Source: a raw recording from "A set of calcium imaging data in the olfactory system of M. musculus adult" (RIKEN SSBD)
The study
Two-photon GCaMP imaging in living adult mice at several levels of the olfactory system (sensory neuron cell bodies, their axon terminals in glomeruli, mitral/tufted cells), comparing activity during nasal airflow and during odors at several dilutions.

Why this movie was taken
It is one trial of many, not chosen for what it shows, and may be uneventful. The mouse is tracheotomized, with artificial sniffing (one cycle per 0.6 s, inferred). GCaMP3 is in mitral/tufted cells (dendrites in glomeruli, inferred). Odor: octylamine 1:100 (inferred from a file label), lasting 12 s. Stimulus times are not recorded; onset near 55 s is only inferred from sampled trials of the series, so odor would run to about 67 s. Both panels show the same 326 x 24 µm strip, 0.66 µm per pixel. Top: fluorescence, lightly smoothed. Bottom: dF/F against the mean of 48-53 s, 4 µm blur: black no change, red +30%, yellow +80%, white +150% or more, blue -25%, cyan -50%. 297 frames, 0.094 s apart, each the mean of 3 scans, cover 48.0-75.9 s of an 81 s recording. There is no motion or bleaching correction, detector offset is not subtracted, and no breathing trace is available.

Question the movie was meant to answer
Does fluorescence in this strip change around the presumed odor period or with the sniff cycle, and if so where, when and in which direction?

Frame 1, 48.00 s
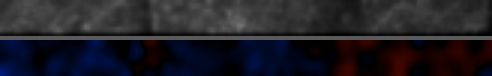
Mitral and tufted cells, the output neurons of the olfactory bulb, are at rest here between odors, their GCaMP3 reporting calcium in what are probably apical dendritic tufts within glomeruli. The strip holds three textured stretches, each roughly 80-120 µm long, separated by a sharp dim seam and a broader dim zone. Those lengths suit mouse glomeruli, so the gaps could be glomerular borders, unlabelled periglomerular cells or a vessel, but a strip 24 µm wide cannot settle it.

In the bulb generally, sensory axons carrying one receptor type converge on a glomerulus and release glutamate onto these tufts, while periglomerular and other local interneurons inhibit them. Calcium can therefore rise with drive or fall below rest when inhibition dominates. Airflow alone can also drive sensory neurons, so artificial sniffing may impose a 0.6 s rhythm. Octylamine, an amine, should arrive near 55 s if the inferred timing holds.

At 48 s, fluorescence is slightly below the reference mean across much of the first two stretches and slightly above it across much of the third. This split could reflect different sniff-locked or spontaneous activity among glomeruli, but slow drift, tissue movement or noise would look the same in one frame. No strong activation is present.

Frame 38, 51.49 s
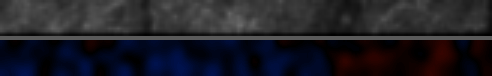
The mitral and tufted cells stay at rest, but resting activity in two of the three stretches already follows the sniff. GCaMP3 in the second stretch rises near 48.7, 49.4, 49.9, 50.5 and 51.2 s, and in the third near 48.5, 49.1, 49.7, 50.4 and 51.0 s, so both swing by only about 2-4% with a cycle close to 0.6 s. Averaged over several cycles neither stretch leaves its reference, so the opening split was one moment of this rhythm rather than a lasting difference in tone.

The second stretch peaks about 0.2 s after the third, and each keeps one timing throughout. Mitral and tufted cells lock to sniffing without odor, with different timing in the two cell types, and moving air is thought to drive sensory neurons partly through mechanosensation (PMC7378796). Artificial airflow therefore probably drives these cells now, with timing set by each glomerulus's own input and local inhibition. The dendritic texture holds its place, and depth movement would not easily give neighbors different timing.

The first stretch shows no clear rhythm. It edges up around 49.0-49.9 s and falls back, within its noise.

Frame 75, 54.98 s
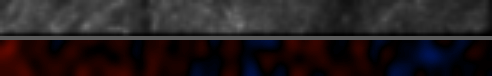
The mitral and tufted cells still show no odor response as the presumed onset arrives, and they keep following the airflow. GCaMP3 in the second stretch peaks near 51.8, 52.3, 53.1, 54.1 and 54.7 s and in the third near 52.2, 52.7, 53.4, 53.9 and 54.5 s, with swings of about 2-5% either side of reference. The third again leads the second by about 0.2-0.3 s, which supports glomerulus-specific timing of airflow-driven input and inhibition rather than noise or a shared movement.

No stretch shifts its average by more than about 2%. Frames that look mostly low in the second stretch, such as 52.05 and 52.71 s, are troughs of this rhythm, and the first stretch's brief rise near 52 s and its weak excess at 54.98 s lie within its resting noise.

The baseline before odor is therefore steady but rhythmic. An odor response should exceed these swings or hold through successive sniffs.

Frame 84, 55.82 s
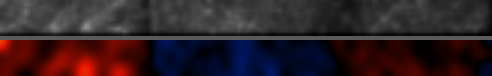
The mitral and tufted cells now split into opposing responses close to the presumed octylamine onset. In the second stretch, GCaMP3 falls below reference from about 55.2 s, spreads through nearly the whole stretch by 55.35-55.5 s, then partly recovers. In the first, calcium climbs between 55.35 and 55.54 s and stays up, reaching about +30% or more in a few bright processes. The third turns weakly positive, no clearer than its earlier fluctuations.

The signs flip at the dim seam, which supports separate glomeruli and argues against uniform drift or simple brightness loss, though depth movement could still contribute. The first glomerulus probably receives excitatory sensory input, while local interneurons may suppress tonic firing in the second. Because the fall precedes the visible rise, its inhibition may come from active glomeruli outside the strip; reduced sensory drive is another possibility.

Both changes break the resting rhythm. The second stretch drops to about -10% when its next airflow-paced peak was due, and the half of the first nearer the seam rises about 15%, well beyond the resting swings. They therefore look like the first odor-bearing sniff rather than ordinary airflow modulation.

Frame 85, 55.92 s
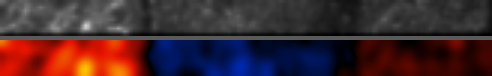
The mitral and tufted cells of the first glomerulus are now strongly activated. Within a single 0.09 s step, GCaMP3 climbs from patches near +30% to about that level or more across most of the stretch, and the brightest processes approach +80%. The same dendrites brighten in place in the raw fluorescence, so tissue movement is an unlikely cause.

So fast and shared a rise probably reflects a burst of firing driven by synchronous sensory glutamate release, with calcium entering through voltage-gated channels and NMDA receptors. Gap junctions and glutamate spillover, known to couple sister cells within a glomerulus, could help recruit the whole tuft. This step follows the first climb by roughly 0.4-0.5 s, so it could be a later sniff carrying more octylamine, but no breathing trace confirms that.

The second stretch stays below reference up to the seam, and its suppression spreads slightly. The third remains weakly positive. This strengthens the case for glomerulus-specific excitation beside inhibition or reduced drive.

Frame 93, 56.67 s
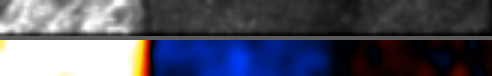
The mitral and tufted cells of the first glomerulus build calcium in steps, as expected if successive sniffs deliver octylamine and recruit more firing. GCaMP3 rises steeply from 55.92 to 56.29 s, nearly levels off until 56.39 s, then climbs again by 56.58 s, exceeding +150% almost everywhere. With the first climb near 55.4 s, the steps fall roughly 0.5-0.6 s apart, close to the sniff period. Each sensory volley probably adds calcium before the last is cleared, and GCaMP3's slow decay would help them sum. The dF/F scale is now saturated, but the raw fluorescence is not, and it puts the mean rise near +200%.

The second stretch stays suppressed for over a second and deepens to about -22% at its centre, outlasting one sniff. Sustained lateral inhibition probably silences tonic firing there, though reduced sensory drive would look similar. The third stretch swings with the sniff between about +1 and +8% but hardly dips below reference since 55.2 s, so a weak early gain is possible even though it falls back by 56.67 s. Excitation still stops sharply at the seam, consistent with a glomerular border.

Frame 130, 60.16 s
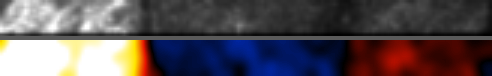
The mitral and tufted cells of the first glomerulus hold high calcium for another 3.5 s, which probably requires continued firing because GCaMP3 would otherwise decay within a second or so. The raw fluorescence, which is not saturated, shows the tuft peaking at roughly +200-230% and rippling by some 10-15% at the 0.6 s sniff period, as expected if each sniff renews the drive. Dendrites toward the seam already ease from about +200% near 57.4 s to about +165% by 60.2 s, while the half away from it stays near its peak until about 59 s and slips only slightly. Sensory adaptation or growing feedback inhibition, including presynaptic inhibition of sensory terminals, could cause this unequal decline.

The second stretch stays suppressed for about 5 s after its first fall, easing from about -14% to between -5 and -11%. This outlasts many sniffs, favouring sustained inhibition or lost drive. Small sniff-paced swings persist inside the suppression, so these cells are not wholly silenced.

The third stretch fluctuates with the sniff around +5% until about 59.8 s, then climbs to about +10%, with one patch near +30%. Slow recruitment or release from inhibition may be beginning, though depth drift could also lift it.

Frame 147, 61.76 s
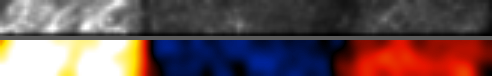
The mitral and tufted cells of the third stretch are now being recruited, some 4-6 s after the first glomerulus fired. GCaMP3 climbs from about +10% at 60.16 s to +16% near 60.7 s, +23% near 61.3 s and +27% by 61.76 s, when much of the stretch nears or passes +30%. The gain builds in steps about one sniff apart and persists while the second stretch stays low, so a uniform brightness change is unlikely, though local depth drift remains possible.

This looks like a slow odor response. Weakly tuned sensory input may be summing over sniffs, or early inhibition may be fading.

The second stretch's suppression lightens at 60.5 and 61.2 s and deepens between, the second time from about -12 to -4%. These lifts recur at the sniff period, so airflow still paces its cells while inhibition or lost drive holds their average down. The first glomerulus remains above the dF/F ceiling over most of its tuft, but the raw fluorescence shows its response slowly waning in both halves, from about +205% and +165% to about +180% and +155%, as adaptation or feedback inhibition would produce.

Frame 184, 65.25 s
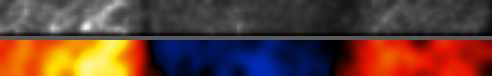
The mitral and tufted cells of the first glomerulus are losing their response about 2-4 s before the presumed octylamine offset. In the half away from the seam, GCaMP3 starts slipping below +150% by 62.89 s and falls faster after 63.46 s, reaching roughly +40-80% by 65.25 s. Processes nearer the seam, which had eased earlier, now fall more slowly and still exceed +80%. The dendrites dim in place, so a sideways shift is unlikely. The fall takes over 2 s, slower than GCaMP3's own decay, and rides on peaks about 0.6 s apart in both halves, so each sniff probably still drives firing, but less each time. In other work mitral-cell calcium responses fall to about half their peak by 15 s of continuous odor (PMC5719977). The unevenness may mean that dendrites of different sister cells adapt at different rates.

The third stretch meanwhile averages about +35-38% from 62.9 to 64.1 s, with one patch near +50%, and eases only slightly, while the second stays suppressed at about -8% with small sniff-paced swings. Odor loss alone should weaken all three, so sensory adaptation or local feedback inhibition fits better, though early, slow odor clearance remains possible. The second's suppression does not shrink as the first glomerulus fades, which weakens any idea that the first is its main source of inhibition.

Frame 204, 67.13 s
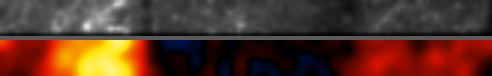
The mitral and tufted cells of the first glomerulus keep losing calcium unevenly: the half away from the seam sinks to roughly +20-30%, while dendrites nearer the seam still reach about +80-120%. A gradual loss confined to part of the tuft fits sister cells differing in adaptation or inhibition, though depth drift could contribute.

Dendrites near the seam also beat with the sniff. GCaMP3 there peaks at 65.34, 65.91, 66.57 and 67.13 s and falls by roughly 15-25 percentage points between, so the cells probably fire a fresh volley each cycle and clear much of its calcium before the next. The second stretch lightens at or just after the last three peaks, and the third has weaker swings near the same times. The texture does not shift sideways with this beat, and the dim zone between the second and third stretches carries little of it, so a rhythmic sensory drive fits better than tissue movement.

Suppression in the second stretch becomes shallower and nearly lifts by 67.13 s, suggesting waning inhibition or returning drive, but it deepened again after a similar lift near 66.5 s. The third eases slightly. No abrupt shared collapse marks odor offset yet.

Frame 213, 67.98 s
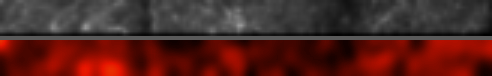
The mitral and tufted cells of the first glomerulus now lose most of their remaining calcium, as expected if octylamine drive ends near the presumed 67 s offset. Near the seam, GCaMP3 drops from about +100% or more in the brightest processes at 67.23 s to roughly +50% by 67.61 s and +20-30% by 67.98 s. This is much faster than the earlier waning and close to the indicator's own decay, so burst firing has probably nearly stopped. A small patch brightens slightly at 67.79 s, roughly when the next sniff peak was due; any volley there is now weak.

The second stretch loses its suppression between 67.1 and 67.4 s and reaches about +10% by 67.98 s. Its low period has lasted 12 s from the first fall at 55.2 s, matching the stated odor exposure, so these cells were probably held down by something that begins and ends with octylamine. Inhibition from odor-driven glomeruli, or sensory drive reduced by the odor, would both fit.

The third stays near +16-19%, so its slow gain does not track this offset. Lingering excitation is possible. The dim zone, where little tuft is labelled, has also sat some 5-9% above reference since about 62 s, so a small part of every stretch's elevation is probably baseline or depth drift.

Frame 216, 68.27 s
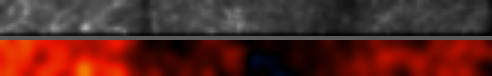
The mitral and tufted cells of the first glomerulus fire up again, about a second after the presumed octylamine offset. GCaMP3 barely changes until 68.08 s, then climbs in two 0.09 s steps from about +10-20% to +30-50% across most of the stretch, with one process higher. The same dendrites brighten in place, and the half away from the seam, which had fallen lower during the odor, now takes part fully.

Firing had therefore paused rather than ended. The rise arrives two sniff periods after the last full beat near 67.13 s, after a cycle that carried almost no volley. A sniff may be carrying residual odor or clean air onto terminals recovering from adaptation or presynaptic inhibition. Post-inhibitory rebound, or a true off response, is also possible.

The second stretch slips from about +10% to +5% as this happens, with one small patch just below reference. A fall of this size is within its sniff-paced swings, so it does not show that the first glomerulus is inhibiting it again. The third barely changes.

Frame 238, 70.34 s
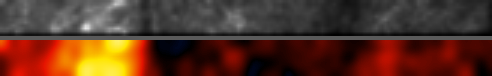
The mitral and tufted cells of the first glomerulus turn their restart into a sustained second response, 1-3 s after the presumed octylamine offset. GCaMP3 eases to about +30% by 68.64 s, jumps by 68.92 s to roughly +50-100%, and by 69.58 s exceeds +100% near the seam. The half away from the seam joins the jump but falls back to about +30-40%, so the tuft's earlier unevenness returns, probably because its sister cells differ in drive or inhibition.

The response beats at the sniff period, with peaks at 68.4, 69.0, 69.6 and 70.15 s and deep falls between, so sensory volleys probably drive it. A single rebound burst is unlikely. Residual odor, recovered sensory terminals or a prolonged off response remain possible. Other studies have seen true off responses in a few percent of juxtaglomerular neurons and glomerular regions (PMC3578271), and small transients after odor that were put down to incomplete clearance (PMC6597857).

The second stretch shows none of its odor-period suppression, swinging between about +2 and +12%. Its peaks now come about 0.25 s after the first's, whereas during the odor the two nearly coincided. With calcium in the first glomerulus near its late-odor level, the missing suppression weakens it as the main inhibitor and makes a simply later odor offset unlikely. Odor-driven inhibition from elsewhere or lost sensory drive fits better. The third holds near +13-19%.

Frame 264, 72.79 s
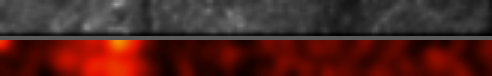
The mitral and tufted cells of the first glomerulus let their second response wane over successive sniffs, about 4 s after it restarted. Near the seam, GCaMP3 averages about +81% at 70.72 s, +70% at 71.38 s, +61% at 71.94 s and +44% at 72.51 s, with a trough after each peak, and reaches roughly +30% by 72.79 s. These beats are about 0.6 s apart, so each sniff probably brings a weaker volley rather than calcium simply decaying.

The half away from the seam is weaker throughout and nears +10% by the end. It ran below the seam side late in the odor too, which supports a lasting difference in drive or inhibition among dendrites, perhaps of different sister cells. Dwindling residual odor or a fading off response could both explain the overall decline.

The second stretch beats as well, but out of step. Its lows, near reference, at 70.8, 71.4, 71.9 and 72.5 s fall on the first's peaks, and its highs of about +10% come between. A sniff-by-sniff inhibition from active glomeruli could do this, but it swung with the airflow before the odor too, so its own input timing is enough. The third stays near +14-20% until 71.4 s, then steps down to about +10%. This weakens steadily upward drift as the cause of its earlier gain, though depth drift remains possible.

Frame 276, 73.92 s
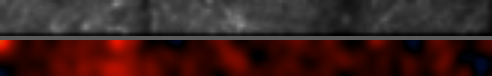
The mitral and tufted cells of the first glomerulus are ending their second response and returning toward rest. Near the seam, GCaMP3 holds at roughly +30-40% through 73.17 s, falls within 0.2 s to about +20%, and reaches roughly +15-20% by 73.92 s, with small patches still near +30%. Holding and then dropping quickly fits a last weak burst followed by calcium clearance, as residual odor or off-response drive runs out. The tuft brightens faintly again at 73.64-73.73 s, one sniff after the 73.1 s high, so the sniff still reaches these cells, but barely.

The second stretch keeps its own beat, with lows near 73.1 and 73.7 s and highs of about +10% near 73.4 and 74.0 s. The dip at 73.73 s is one trough of this rhythm, not renewed suppression, and the cells are again paced mainly by the sniff.

The third falls to about +5%, with spots at or just below reference by 73.92 s. The dim zone beside it reads just as high, so most of what remains is probably baseline, and the odor-period gain has essentially cleared. That fits a slow, weak response decaying after the odor better than lasting drift.

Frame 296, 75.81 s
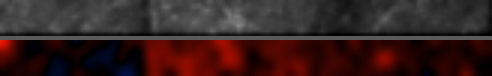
The mitral and tufted cells of the first glomerulus finish their second response and return to rest. GCaMP3 near the seam drops from about +15-25% to about +5% by 74.58 s, stays almost flat through 75.15 s, then reaches reference, with patches slightly below, by 75.81 s. Afterhyperpolarization or lingering feedback inhibition could cause this undershoot, but it is within resting flicker. One spot at the strip's edge stays bright, possibly tissue shifted by movement.

The second stretch beats with the sniff. It peaks near 74.0, 74.7, 75.2 and 75.8 s at about +9 to +13% and falls to about +2-4% between, a swing somewhat larger than before the odor. With odor-period suppression gone, airflow again paces these cells, perhaps with stronger drive or weaker inhibition than before. The contrast across the seam at 75.81 s is one peak of this rhythm beside a resting neighbor, not renewed opposition between glomeruli.

The third stays patchy at about +5%, and the dim zone sits equally high, so its slow gain has probably cleared, leaving a small shared drift in baseline or depth. Part of the second stretch's positive average probably has the same origin.

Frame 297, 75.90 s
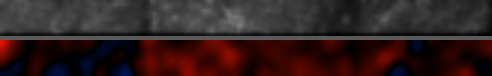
The mitral and tufted cells end the movie close to their pre-odor state, and this last 0.09 s step brings no new event. The second stretch eases slightly from its 75.81 s high, as the falling side of a sniff-paced peak would, and the opposite signs across the seam weaken with it. The first glomerulus keeps its shallow patches below reference, so any undershoot is no deeper, and the third is mixed around a slightly raised reference.

Across the recording, GCaMP3 supports strong, stepwise excitation of the first glomerulus near the presumed odor onset, suppression of the second beside it for 12 s, and a slow, weak gain in the third that rose and cleared while a smaller drift persisted. The first also shows a second response after the presumed offset, whose cause stays open without stimulus times. A 0.6 s rhythm runs through the second and third stretches from start to finish and through the first whenever it is active, with different timing in different stretches. That makes airflow pacing very likely, although no breathing trace gives the phase of the sniff itself.

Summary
Mitral and tufted cells gather receptor-specific sensory input in glomeruli, where local interneurons can also inhibit them, so their dendritic GCaMP3 signal can rise or fall. Three stretches of tissue, probably separate glomeruli, were steady on average until about 55 s, while the second and third swung by a few percent every 0.6 s. The second then fell below reference from 55.2 s, and the first began climbing at about 55.4 s, stepping past +150% across most of its tuft by 56.6 s and peaking near +200-230% in the raw fluorescence. The first waned gradually from about 57.5-60 s and faster after 62.9 s, unevenly and sniff by sniff, probably through adaptation or feedback inhibition, then dropped to about +15-20% by 68 s. The second stayed low, with sniff-paced lifts, until about 67.2 s, 12 s after it fell. The third gained slowly from about 59.8 s to roughly +35-40% on average by 63-64 s, then faded. From 68.2 s the first glomerulus responded again in sniff-paced beats, exceeding +100% near the seam by 69.6 s and returning near reference by about 75 s. By 75.9 s all three were close to rest, apart from a small baseline rise of about 5% that the dim zone shared.

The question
Yes to both parts. Fluorescence changes around the presumed odor period, and the direction depends on the stretch: the first rises strongly (55.92 and 65.25 s), the second falls by about 10-14% on average and up to about 22% at its centre (same frames), and the third rises weakly and late (65.25 s). The three other octylamine trials of this strip show the same strong, suppressed and slow responses, so chance or depth drift is an unlikely main cause. Attribution to octylamine still rests on inferred timing, but the 12 s of suppression matches the stated exposure.

Fluorescence also follows the sniff cycle. A rhythm at 0.60 s stands clearly above noise in the second and third stretches before, during and after odor, and in the first during its odor and second responses, again in all four trials. Before odor the third peaks about 0.2 s ahead of the second, so it is not one shared movement, and the texture does not shift sideways at this period. Without a breathing trace, the phase relative to inhalation, and whether moving air or a trace of smell drives it at rest, stay unknown.

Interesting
1. The first glomerulus responds again after the presumed offset (68.2-74 s). It does so after a similar dip in every trial compared, so the event is reliable. An off response, residual odor, or terminals recovering from presynaptic inhibition could cause it; a simply later offset is less likely, because the second stretch was released at 67.2 s. Recording valve and photoionization signals, varying odor duration and imaging sensory terminals would separate these.

2. Suppression in the second stretch precedes the first's visible rise here and does not return during its second response (70.34 s), when the first glomerulus is about as active as it was late in the odor. Inhibition from other glomeruli, or lost sensory drive, therefore fits better than inhibition from the first alone. I am moderately confident. Wider-field imaging, terminal imaging and local GABA-receptor block could test it.

3. Odor changes when in the sniff the second stretch peaks. Relative to the third, it peaks about 0.15-0.2 s later before odor, within 0.1 s during it and nearly 0.3 s later afterwards, and all four trials show this order. Odor may thus be encoded in the timing of airflow-driven activity as well as its size. Both stretches change, so the shift is measured and its cause is a guess; a breathing trace and odor-free trials would test it.

4. The two halves of the first glomerulus adapt differently. Dendrites near the seam ease first but slowly, while those away from it hold longer and then fall further (65.25 s), and they stay weaker in the second response (70.34 s). Sister cells may differ in adaptation or inhibition, or the stretch may span two glomeruli. Sister cells are known to respond diversely to one odor (PMC5890244). Repeated trials with motion correction, sparse labelling and glomerular reconstruction would help.

